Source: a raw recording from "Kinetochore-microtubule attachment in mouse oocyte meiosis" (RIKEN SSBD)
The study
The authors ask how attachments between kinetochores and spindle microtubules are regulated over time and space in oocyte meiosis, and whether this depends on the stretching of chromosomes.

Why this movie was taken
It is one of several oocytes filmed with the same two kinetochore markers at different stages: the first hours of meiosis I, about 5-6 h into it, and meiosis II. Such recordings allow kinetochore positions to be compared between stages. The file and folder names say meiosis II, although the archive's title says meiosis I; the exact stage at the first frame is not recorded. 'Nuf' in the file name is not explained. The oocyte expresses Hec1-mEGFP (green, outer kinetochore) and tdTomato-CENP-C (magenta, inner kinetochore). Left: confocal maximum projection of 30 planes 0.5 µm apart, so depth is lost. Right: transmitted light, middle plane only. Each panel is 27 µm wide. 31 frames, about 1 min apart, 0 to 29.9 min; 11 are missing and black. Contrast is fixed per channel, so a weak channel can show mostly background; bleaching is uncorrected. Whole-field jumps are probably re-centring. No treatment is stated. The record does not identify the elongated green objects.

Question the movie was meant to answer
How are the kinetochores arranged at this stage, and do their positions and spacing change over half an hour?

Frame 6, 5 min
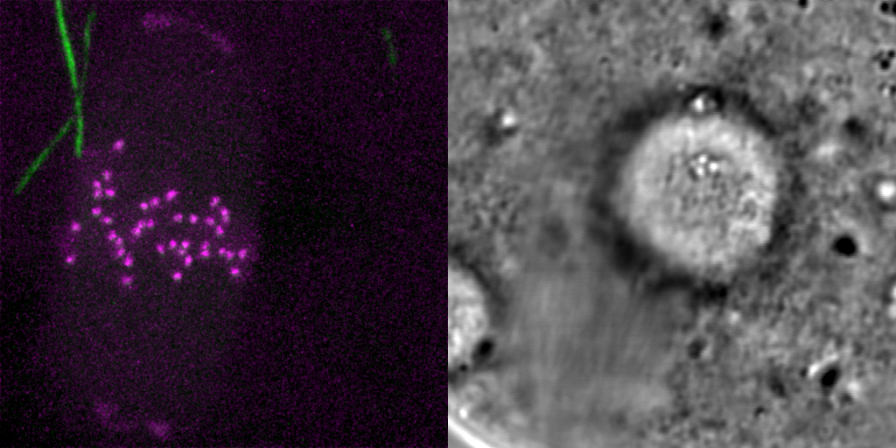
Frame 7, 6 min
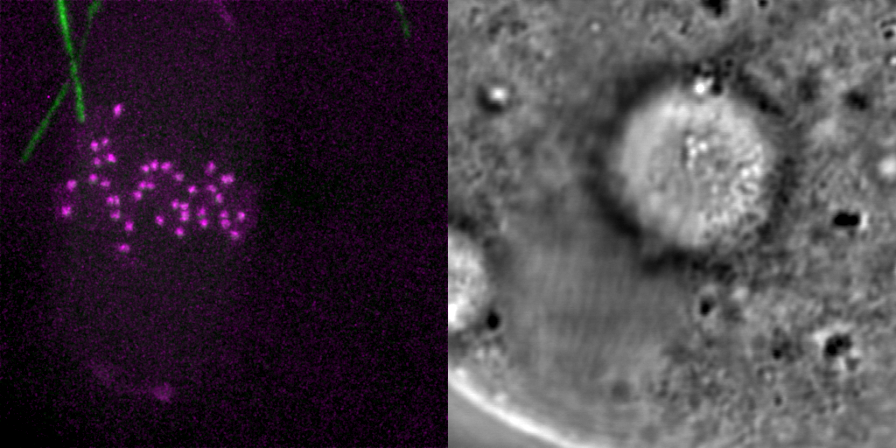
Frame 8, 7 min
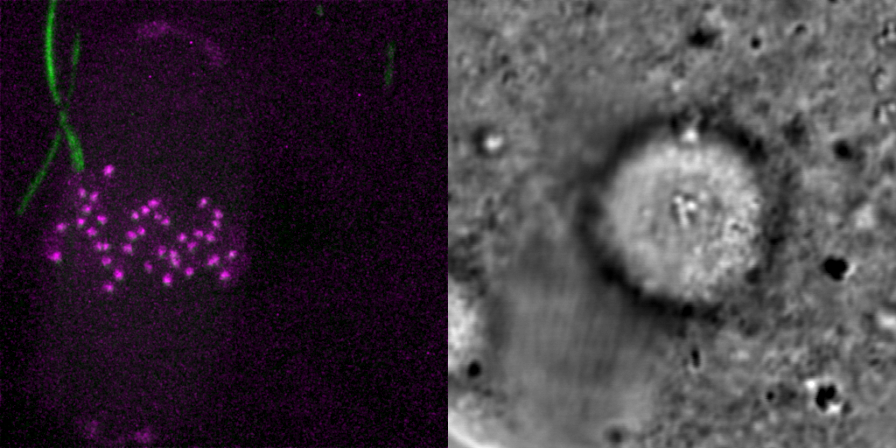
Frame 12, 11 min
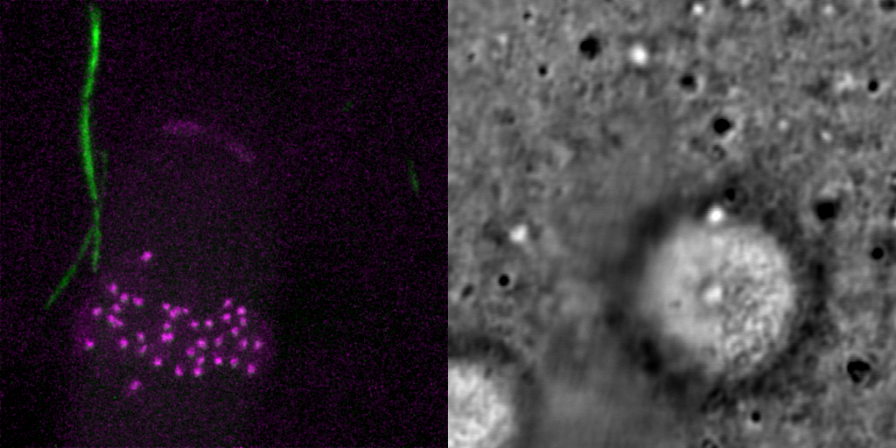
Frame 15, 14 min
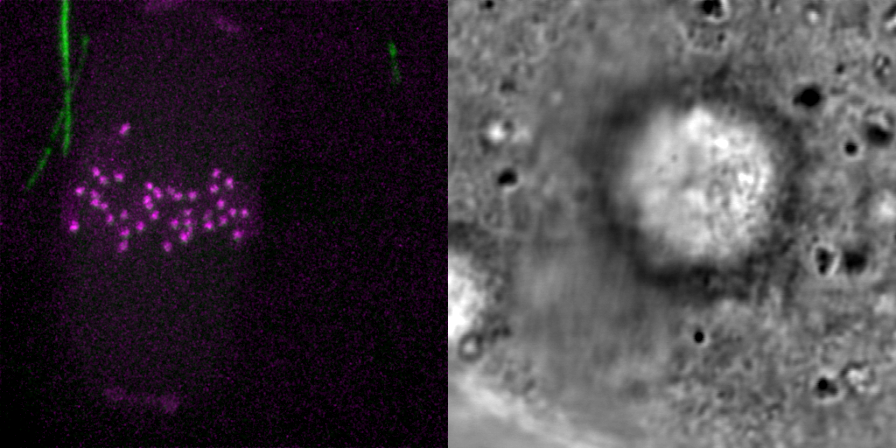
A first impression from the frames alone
Objects on both sides of the spindle drift cortexward relative to the kinetochores, as if spindle and cytoplasm slide past each other. Seen by eye: relative to the kinetochore band, the round body and the short rod on its far side each move roughly 2-3 µm toward the cortex, mostly by about 14-16 min, and then nearly stop. The filament on the other flank moves the same way, but much farther. The second refractile body near the cortex perhaps shifts slightly in that direction too, but is often clipped. The notes describe the body's drift and the filament's advance separately. A shared direction points to one cause. Inference: either the cytoplasm around the spindle streams toward the nearby cortex, or the spindle retreats inward through quiet cytoplasm. The apparently wider pole-to-surface gap noted at 22 min would fit retreat, but the focus had changed. Established: actin-driven streaming in mouse meiosis II oocytes helps hold the spindle near the cortex, so flow could be the force acting on this spindle.

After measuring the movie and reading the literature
Egg spindle and surrounding cytoplasm slide slowly apart
In one mouse egg filmed for half an hour, a large round body, three granules and green filaments beside the chromosome-sorting spindle all moved about 2 µm or more toward the nearby cell surface relative to the spindle, and the surface itself seemed to move away too, so the spindle may have backed inward a little through slowly flowing cytoplasm.

A mouse egg in meiosis II keeps its spindle near the cell surface. Published work, including one paper from RIKEN with T. S. Kitajima among its authors, shows cytoplasm flowing toward the surface in the middle of such eggs, thought to press the spindle outward (also 36). The first reader saw objects on both sides of this spindle drift toward the surface and asked whether the cytoplasm flows or the spindle backs away.

The limits come first. This is one egg. The decisive tests, three-dimensional tracking and actin inhibition, cannot be run on these data. Of the two other movies with a trackable body, only one has a pole near the surface, and there the body moves slightly the other way.

Within this egg the sliding is real. All six objects that could be tracked moved toward the surface relative to the spindle, whose poles stayed in place to within about 0.6 µm along the axis. The large round body moved 2.7±0.4 µm per 30 min, and 3.0±0.3 µm against the pole cap. Three granules moved 3.0, 5.7 and 7.7 µm per 30 min; the fastest matches the filament tip beside it (7.8±1.3). The filament's advance may therefore be passive transport, although growth is not excluded. The rod stopped after about 16 min as reported; the body did not.

The egg surface helps to tell the two ideas apart, but imperfectly. The rim recedes from the spindle in step with the body, and still does after correction for focus (2.0-3.6 µm per 30 min) and on dropping any one frame; the green background edge recedes by 1.5-2.4 µm. The red edge does not recede at any threshold, and the rim can jump 2 µm with focus alone. Retreat is about an even bet. Two of three granules outrun the surface, as streaming would make them; the third does not.

Could the imaging have produced this? Transmitted light is a single plane, so focus shifts can mimic rim movement. The fluorescence is a depth projection, so movement in depth is lost, and 11 missing frames leave gaps. Focus correction hardly changes the body's drift, so imaging alone is unlikely to explain the sliding, but it could explain the apparent retreat. Velocimetry was too unstable to use.

Neither the record nor the abstract mentions this; the paper's text was not found. Flow in this direction is in print. Only the possible retreat against it would be new, and it is unproven.

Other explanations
1. Streaming toward a fixed cortex, no retreat (about 0.3). For: known flow, unequal object speeds, static red edge, body ahead of green edge. Against: focus-corrected rim and green edge recede.
2. Pure retreat through quiet cytoplasm (about 0.12). For: body, right-mid granule and rim move together. Against: two granules and the filament tip go faster.
3. Focus or z drift alone (about 0.1). For: the rim moves with focus, about 0.7-0.8 µm per SD of three proxies. Against: the body's slope hardly changes with focus correction (2.35-3.33), and rod and filament come from the max projection.
4. Spindle rotation alone (under 0.05). For: the bottom cap moves sideways 1.25±0.64 µm per 30 min. Against: rotation moves the two flanks in opposite directions. It may explain part of the left-right difference.
5. Registration error from chromosome congression (under 0.05). Against: the body moves 3.0 µm per 30 min against the pole cap.
6. Filament growth, for the filament only: not excluded.

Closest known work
PMC4966953 (opened, passages), the nearest: Niwayama et al. 2016, T. S. Kitajima a co-author, work at RIKEN. Velocimetry of mouse metaphase II oocytes at 1-min intervals: central flow toward the actin cap, cortical flow away from it, almost stationary, thought to push the spindle toward the cap. Same: stage, interval, direction on the flanks. Different: no spindle receding from the surface in the passages read.

PMC8448345 (opened, passages): metaphase II flow toward the polarized cortex; in anaphase II it reverses, and with Cdc42 inhibition spindles relocate inward with reverse flows of 0.31 µm/min. Same: metaphase direction and speed scale. Different: retreat there needs anaphase and Cdc42 inhibition and goes with flow away from the cortex.

PMC6680117 (opened): meiosis II chromosome dynamics; nothing on sliding in the passages found.

PMC6959240, PMC6168559, PMC3179692 (search summaries only, not opened): meiosis I spindle migration, anaphase spindle movement, polar body extrusion.

What is left as new: only a possible inward shift of a metaphase-like spindle, with no stated treatment, against that flow; one egg, unproven.

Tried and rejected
Summed velocimetry: a check looked clean, but changes of axis and threshold moved the spindle interior to +1.4 and +1.1 µm and widened the intervals, so it is not used as evidence. The axis from the plate's short axis was wrong in some movies and was replaced by the cap axis. The first fluorescence-edge plot failed, and was redone at one threshold, then five. One script failed on a missing library. Automatic filament and rod detection was noisy and clipped. The meiosis I 5-6 h movie gave no usable comparison.

